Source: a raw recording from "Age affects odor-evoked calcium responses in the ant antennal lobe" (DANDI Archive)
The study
The authors image calcium in the antennal lobe of living clonal raider ants (Ooceraea biroi) during odour stimulation, to ask whether odour coding differs between young, nurse-like ants (about two weeks old) and older, forager-like ants (about two months old).

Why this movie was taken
It is one of many recordings pairing ants of two ages with five general odorants, two alarm pheromones or solvent, at 3% or 48%. This 18-day-old worker received 48% isopropanol, a general odorant, triggered from 2.4 to 7.4 s. GCaMP6s (brighter when calcium rises) is in Orco-positive olfactory sensory neurons, whose axons end in the glomeruli. Right antennal lobe, two-photon; up is lateral, right is anterior. Top row: mean of 4 planes 25-70 µm deep; bottom row: mean of 4 planes 85-130 µm deep. Left: fluorescence, with separate contrast for each row. Right: dF/F against the first 3 volumes (dark grey none, brighter a rise, black a fall). 40 volumes, 1.21 s apart, 0-47.18 s; 0.385 µm per pixel. Only 8 of 33 planes are used, so some glomeruli are missed. Planes were aligned in x and y only; depth shifts can cause flicker or mottling, and bleaching slow dimming.

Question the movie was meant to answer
Does calcium in the sensory axons change around the isopropanol stimulus, and if so where, when and for how long?

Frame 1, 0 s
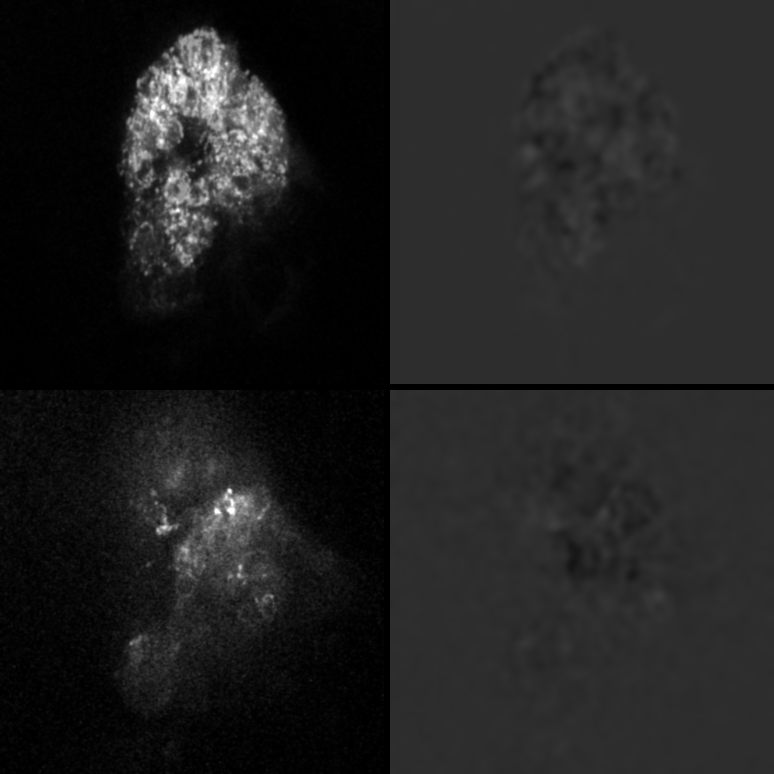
The antennal lobe is the ant's first olfactory relay. In the antenna, each sensory neuron typically pairs one odorant receptor with the co-receptor Orco, and neurons sharing a receptor generally converge on one glomerulus. Odour binding opens the receptor-Orco channel, spikes travel down the axon, and calcium enters the terminals and drives transmitter release onto projection neurons and local interneurons. Those partners are unlabelled, so GCaMP6s reports only the sensory input. Clonal raider ants have about 500 glomeruli, and the experiment asks which of those sampled isopropanol recruits, and for how long.

At 0 s the lobe is at rest, 2.4 s before the odour is triggered. In the shallow planes, labelled terminals outline tightly packed glomeruli, some as rims with dimmer centres, around an unlabelled core that probably holds the neurites of other cells. Deeper, signal is sparser: a few intense puncta, perhaps axon bundles or varicosities, lie near fainter neuropil, and a dim rounded territory sits at the medial, posterior side. This resting brightness reflects indicator and axon density as well as calcium, so it does not rank activity. The dF/F maps show only faint mottling and no glomerulus-shaped rise, though this volume belongs to its own baseline and would look nearly flat anyway.

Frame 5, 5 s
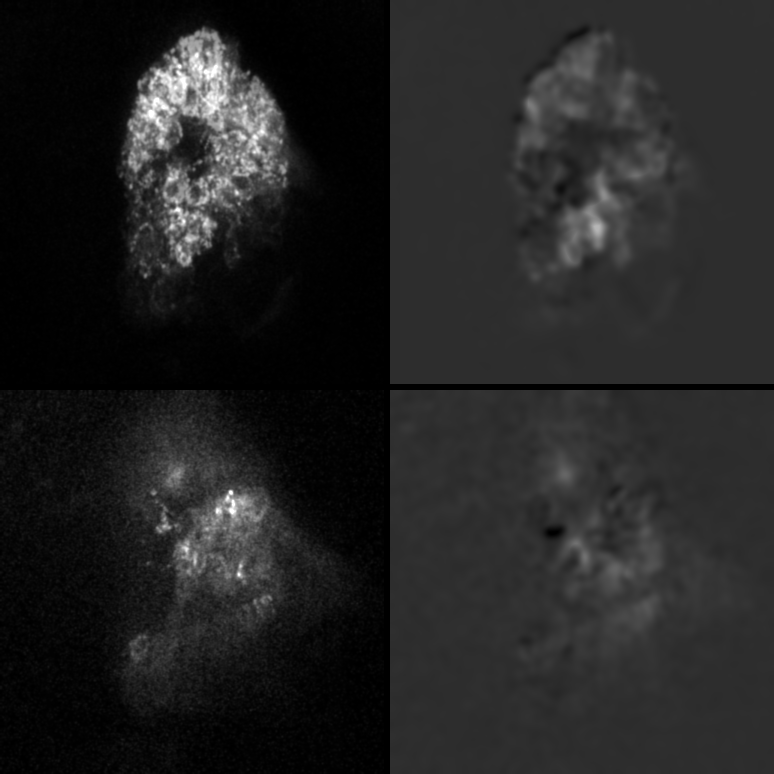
Isopropanol is probably now driving sensory axons in many shallow glomeruli and beginning to reach the deep ones. Calcium signal first climbs in a compact medial group of shallow terminals, about 1 s after the trigger, and reaches about 40% above baseline one volume later. By then a weaker rise of about 15% spreads through the lateral and anterior neuropil, while the posterior flank lags and the central core, which holds few labelled terminals, stays flat. Recruited receptors would depolarise their axons, and calcium entering the terminals builds GCaMP6s signal over successive volumes. The uneven pattern fits some glomeruli receiving much stronger input than others, though single glomeruli cannot be separated confidently here. Averaged over the deep neuropil, signal is also about 14% up, the first rise there that clearly exceeds the resting scatter.

The lobe also shifts in depth as the odour arrives, with faint new outlines anterior to the medial patch. The earliest medial signal coincides with that step, so its lead over the other glomeruli is less secure than the broad rise, which is hard to explain as movement because large regions brighten together while the core does not.

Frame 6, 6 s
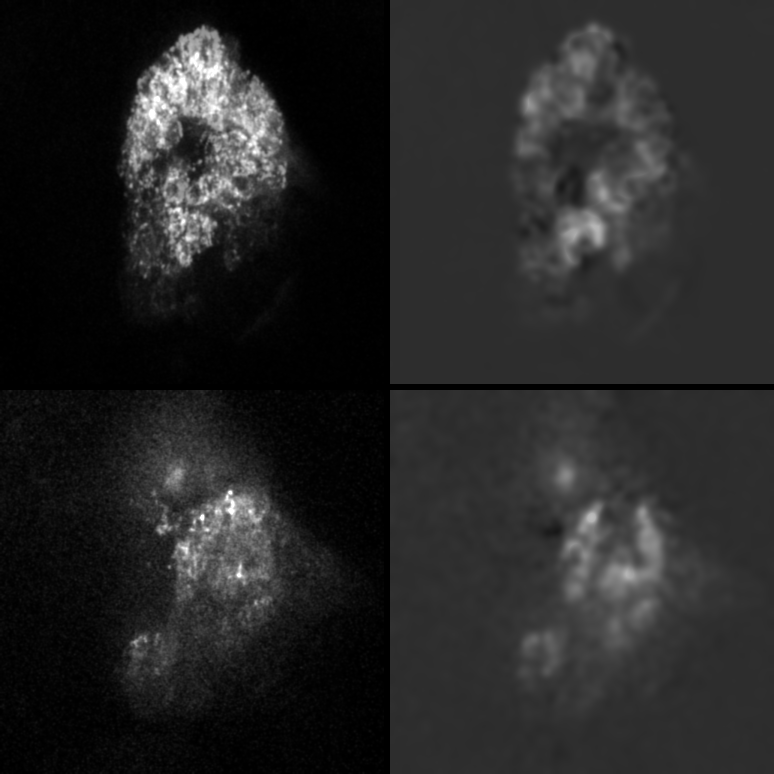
Sensory axons are recruited quickly in the deep glomeruli while isopropanol is still on. Within one volume the main deep neuropil climbs from about 14% to about 40% above baseline, first along its posterior and anterior borders, joined in part medially, and the dim medial-posterior territory rises by a similar amount as a ring. New puncta appear there, as expected when resting terminals that were too dim to see load with calcium; some axial movement may add to the texture, but it would not readily lift separate deep territories together.

The shallow terminals keep gaining too. Lateral and anterior glomeruli reach about 20%, now resolved as separate rims, and the medial group holds a stronger signal as a compact horseshoe with a less active hollow. In other Hymenoptera, sensory axons enter a glomerulus through its outer rim (in hornets, PMC5469875), so these shapes could be responding rims, though no glomerulus can be identified.

A small lateral deep spot is also bright, but it already brightened and dimmed before the odour could have acted, so it is a poor response candidate.

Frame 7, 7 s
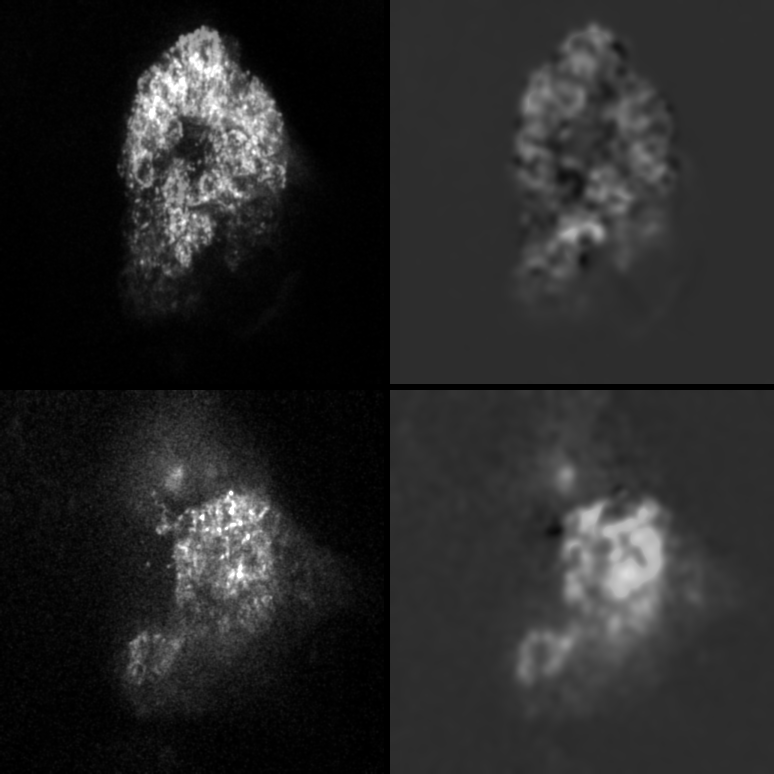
Calcium keeps loading the deep sensory terminals as the isopropanol pulse ends. The anterior deep neuropil goes within one volume from about 40% to about twice its resting brightness, the posterior part reaches about 70%, and the medial-posterior territory rises similarly, with sharper rims and an anterior extension. The new granular texture and extra puncta are what filling terminals would look like, because glomeruli barely visible at rest now outshine the old bright puncta. The lobe does shift slightly in depth and the dim baseline exaggerates dF/F, but the rise is too large, and too coordinated across separate territories, to be mainly movement.

In the shallow glomeruli, lateral and anterior terminals hold about 20% above baseline, and the posterior flank, which lagged, now catches up with clear rims. The medial horseshoe shrinks to its lateral arc for this volume, so its earlier shape is less secure as a single responding rim, and the loss need not mean that its axons have stopped firing.

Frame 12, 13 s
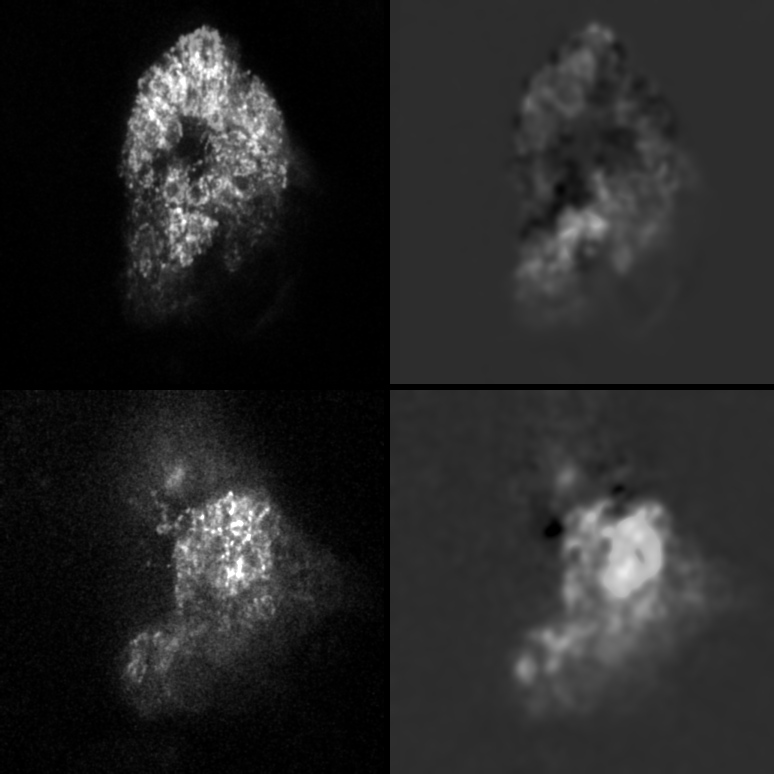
Sensory axons feeding the deep glomeruli keep a high calcium load after the isopropanol pulse ends. The anterior territory, filled into a compact rounded shape, peaks at about 130% above its resting brightness near 10 s, roughly 2 s after the trigger ended, and has eased only slightly by 13 s. The medial-posterior territory stays close to its own peak, while the posterior deep neuropil is already lower than at 7 s. Lingering odour, continued firing or slow calcium clearance could each prolong the load.

The shallow terminals follow a shorter course. Their lateral and anterior rise peaks near 8 s and has halved by 13 s, so these axons probably lose their input, or clear their calcium, sooner. The medial group refills just after the pulse, peaks at about 65%, then varies in shape and is weaker by 13 s.

The lobe meanwhile rocks between depth positions: shallow rims sharpen, blur, return and blur again, and the small lateral deep spot dims and recovers with it. The deep and lateral shallow averages change much more smoothly than that spot, which supports calcium as their cause.

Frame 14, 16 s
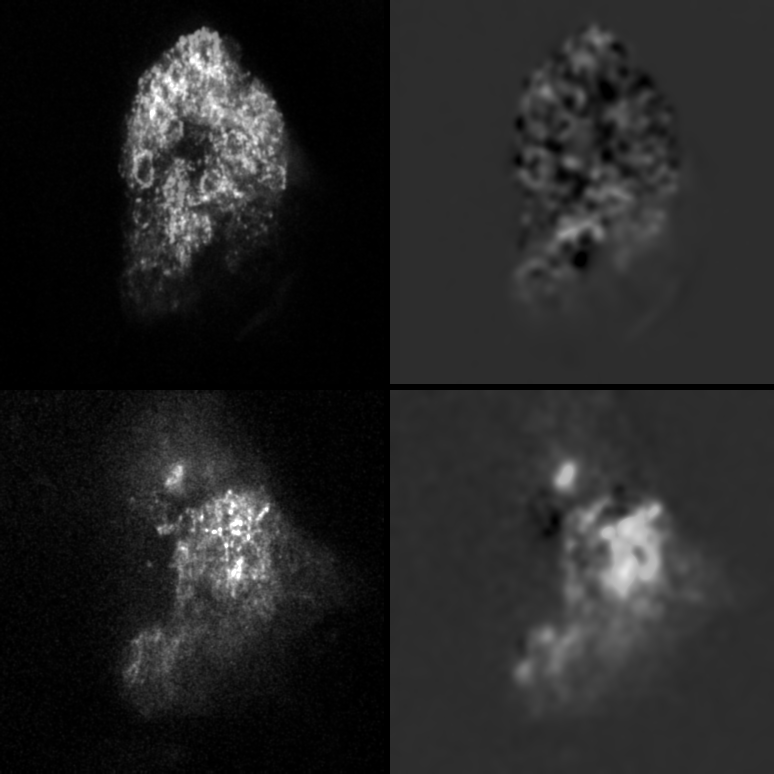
Calcium is beginning to clear from the sensory terminals, and a depth shift makes the fall look abrupt. Since its peak near 10 s the anterior deep rise has lost about a quarter of its height, part of it in the single volume in which the lobe moved. It persists more than 8 s after the trigger ended, but loses its filled, rounded outline, gaining a larger hollow and a narrow extension along a newly sharp, fibre-like bright structure, so the shape at 13 s cannot be taken as the extent of a responding group. The posterior deep rise falls further, to about half its maximum.

The shallow response is nearly over: lateral and anterior glomeruli are only a few per cent above baseline, and the medial patch narrows to a thin arc. The lobe largely holds its new depth after the step. Shallow rings sharpen on the posterior flank and beside the core, dF/F breaks into paired rises and falls throughout the neuropil, and the small lateral deep spot brightens at the same moment, so these local changes reflect tissue moving rather than axons switching on or off.

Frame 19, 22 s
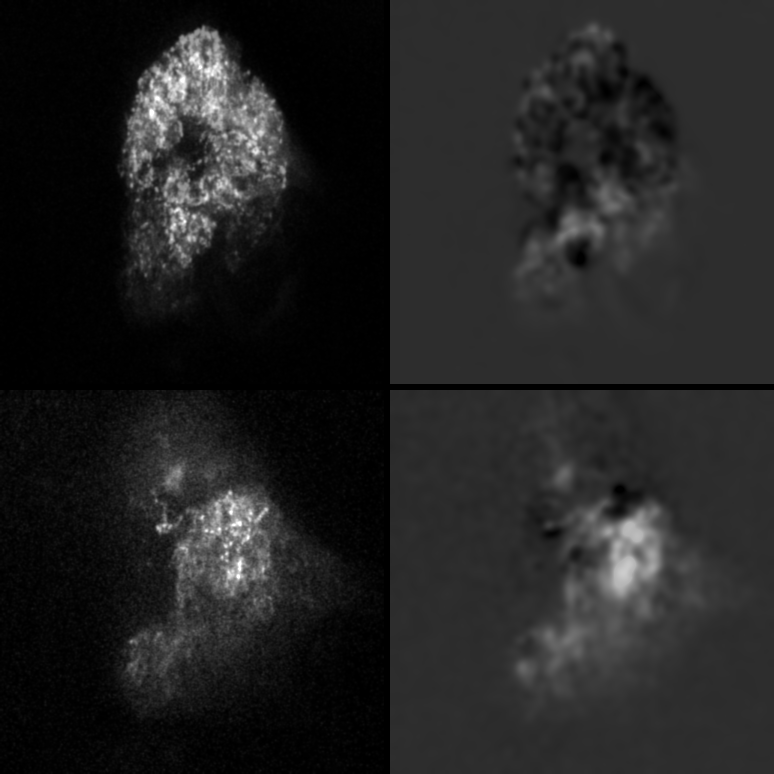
Calcium continues to clear from the deep anterior axon terminals. Their rise weakens and contracts, its middle opening until the medial part stands apart from smaller lateral foci, and by 22 s it is down to about half its peak, almost 15 s after the trigger ended. The lobe keeps rocking in depth, but the rise is weaker at 19 s than at 16 s, when posterior shallow rings and the lateral deep spot look similarly sharp, and weaker at 22 s than at 18 s, when both are blurred. A real decline therefore explains this better than movement alone. In mouse sensory neurons, GCaMP6s signals from single impulses fall with a time constant near 0.7 s (PMC5898788), so waning input or slow calcium clearance is probably setting this pace, not the sensor alone.

The shallow glomeruli have finished sooner: their lateral and anterior signal crosses baseline near 17 to 19 s and is now slightly below it. Bleaching or a lasting depth offset could cause this dimming, which reaches the core too, so it is not evidence that their axons were inhibited. The medial arc persists more weakly beside a fixed dark spot, which may be displaced tissue.

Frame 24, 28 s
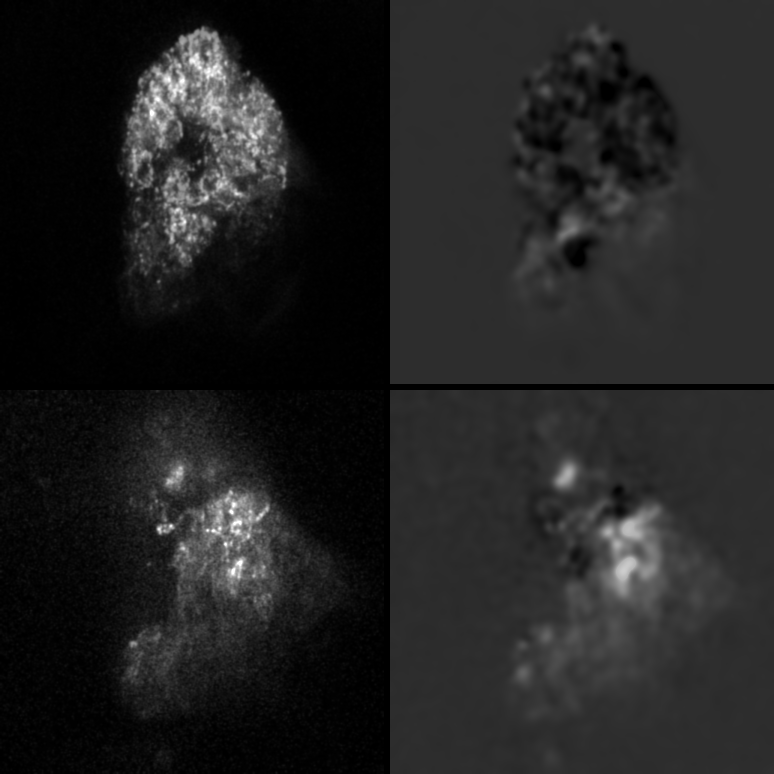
Calcium continues to clear from the deep anterior sensory terminals, but slowly. The cleanest comparison is between 22 and 27 s, when the lobe returns to a similar depth position, with the lateral deep spot dim and shallow rings soft: the anterior rise is weaker and less filled the second time. By 28 s it is broken into curved foci, still about 60% above its resting brightness some 20 s after the trigger ended. Sensor kinetics alone probably cannot explain so long a tail; lingering odour, continued firing or slow calcium clearance could. A lasting depth offset may shape the foci, especially along the fibre-like structure, but the territory as a whole declines gradually through the rocking. The medial-posterior deep territory fades on a similar course.

The medial shallow arc also weakens between the matched positions, consistent with fading input there. The dark spot beside it enlarges and shrinks as the lobe rocks, which supports displaced tissue rather than inhibited axons. No newly recruited glomerular group is evident.

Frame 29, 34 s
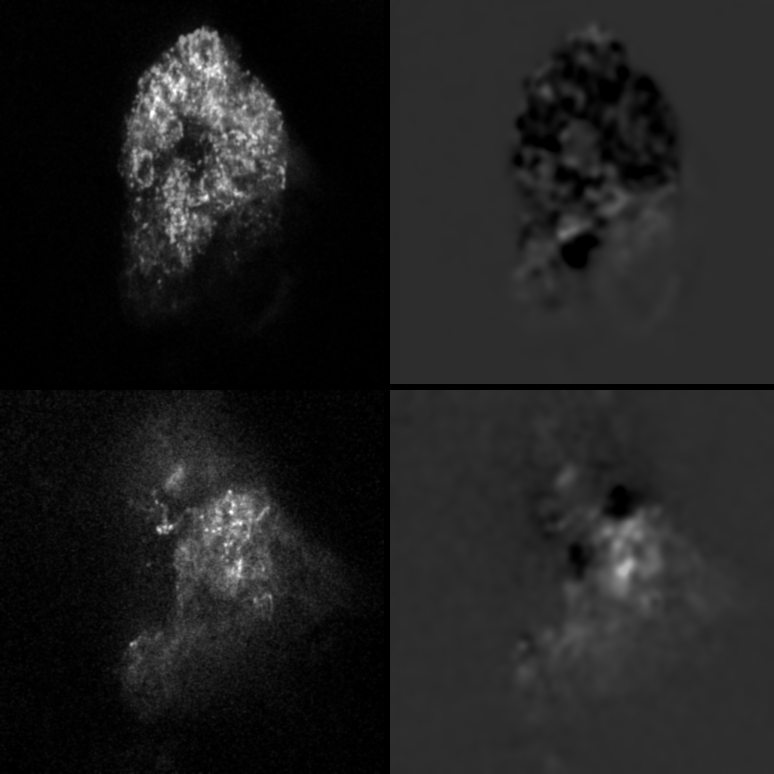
Calcium in the deep anterior sensory terminals keeps falling, and almost 27 s after the trigger ended the territory is about a third above its resting brightness. The decline is gradual: it loses a similar amount in each volume from 28 to 31 s, then more slowly to 34 s. The lateral deep spot, by contrast, collapses within one volume between 29 and 30 s, so the lobe probably shifted in depth then without producing a matching drop in the territory's average. Slowly clearing calcium or lingering odour therefore explains the remaining signal best. A depth offset still shapes its fainter, granular pattern, since its brightest medial focus overlies an intense structure in the fluorescence and dark spots on the territory's lateral and posterior borders deepen in place, as expected if labelled puncta left these planes.

The medial shallow arc persists directly against its dark neighbour, a pairing that could be displaced tissue, so this remnant is not good evidence of continuing input. Shallow dimming deepens slowly, and no new glomerular group is recruited.

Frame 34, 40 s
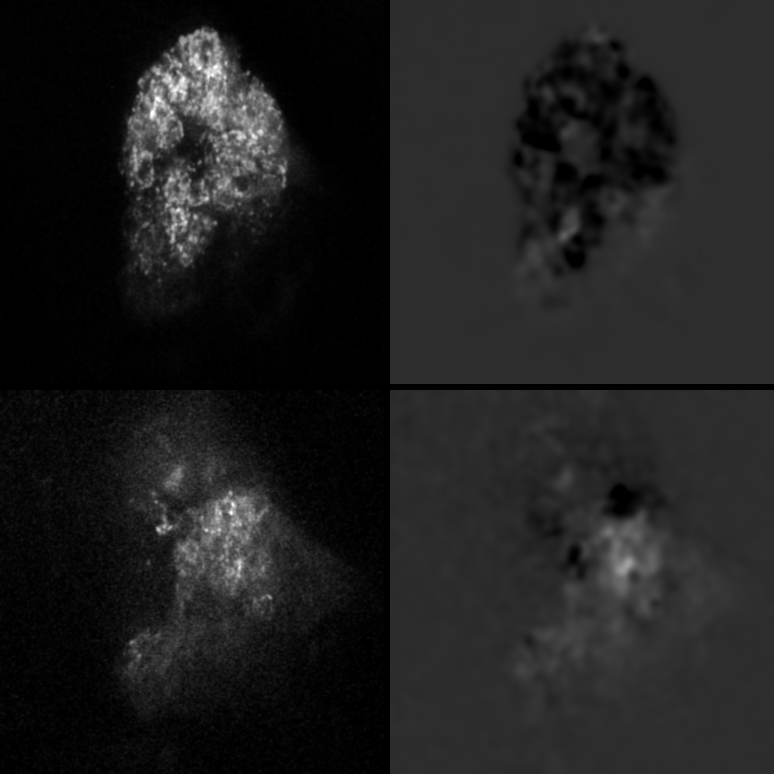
The deep anterior sensory terminals are still slowly losing calcium signal, and no new response appears. Their average slips from about a third above resting brightness at 34 s to about a quarter at 40 s, some 33 s after the trigger ended. The fall is uneven: the lateral part keeps fading while the brightest medial focus holds, so slow calcium clearance or lingering input probably continues alongside a lasting depth offset that props up that focus.

The lobe goes on rocking. The small lateral deep spot flares within one volume at 35 s, holds at 36 s, then fades by 40 s, and the shallow posterior rings stay sharp until 38 s, then blur. Spot and rings do not switch together, probably through tilt or movement partway through a volume, so neither alone fixes the depth. The anterior territory's average does not flare with the spot.

Shallow dimming lifts by only a few per cent at 39 s, while the medial arc nearly vanishes and then reappears beside its shrinking dark neighbour. That brief reversal is probably displaced tissue; the slow loss beneath it, which the terminal-poor core shares, is what bleaching would give.

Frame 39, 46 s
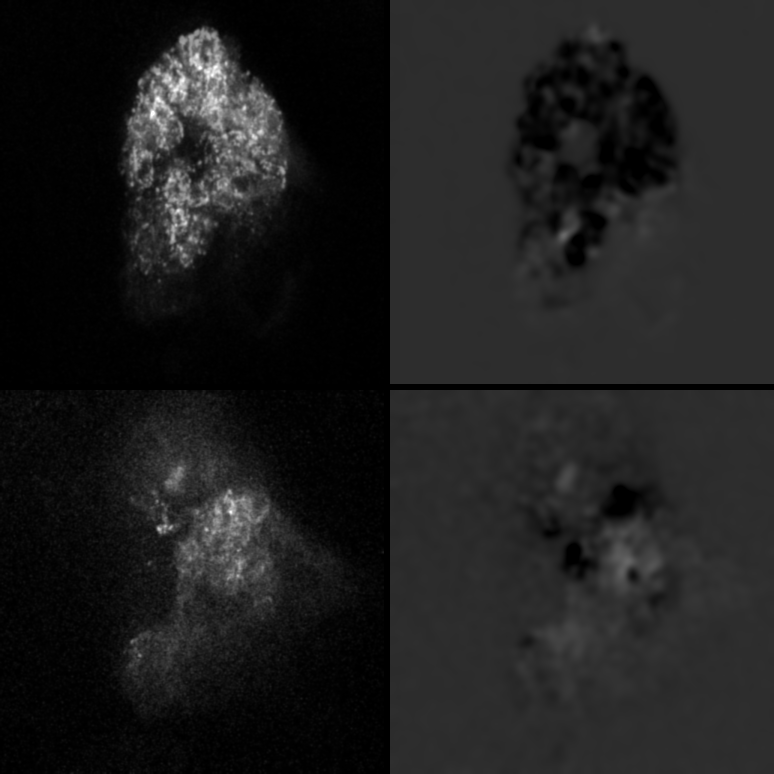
Calcium signal in the deep anterior sensory terminals is approaching its resting level, almost 39 s after the trigger ended. The average falls from about 25% above baseline at 40 s to under 10% at 46 s, continuing the slow decline, although the medial part stays higher. The medial-posterior territory has faded to within a few per cent of baseline, which suggests that separate deep groups clear on a similar slow schedule, through waning input or slow calcium clearance.

The lobe rocks again: the small lateral deep spot flares at 41 to 42 s, then falls by 44 s, while shallow dimming and the dark spot beside the medial arc deepen and then partly ease. Such coordinated change across layers suits movement better than a spontaneous calcium burst in one group of axons, and the anterior rise does not follow this flare back up. It breaks into foci, then is weaker and flatter at 45 and 46 s than at 40 s, when the lateral spot was similarly dim. A dark pit sharpens inside the territory and the spots on its borders persist, so a depth offset distorts the last traces, and bleaching would also lower them; the exact end of the response stays uncertain.

The medial shallow arc returns only faintly, and no new glomerular group is recruited.

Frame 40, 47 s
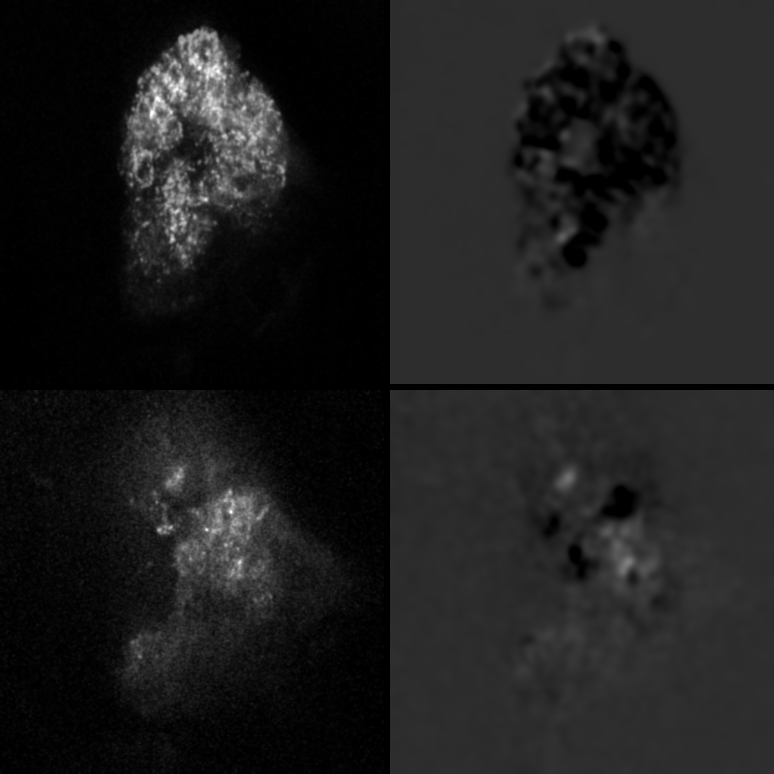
The sensory axons add no convincing new response in the last volume, and the deep anterior terminals stay less than 10% above resting brightness almost 40 s after the trigger ended. The medial-posterior territory is within a few per cent of baseline, as in the volume before. The lobe probably shifts in depth once more: within 1.2 s the small lateral deep spot brightens, the anterior patch breaks into foci, the brightest beside the dark pit, and shallow dimming joins into a band along the core's medial edge. Opposite local changes this abrupt fit tissue movement better than calcium entry or inhibition, and the average over the anterior territory barely changes with them.

Overall, isopropanol probably raised calcium broadly in the shallow terminals, most strongly in a medial group, for about 15 s from soon after onset. It raised it more strongly and more slowly in the deep glomeruli, anterior most of all, where the signal peaked after the pulse and faded over the rest of the recording. Slow clearance and lingering input cannot be separated as the cause of that long tail.

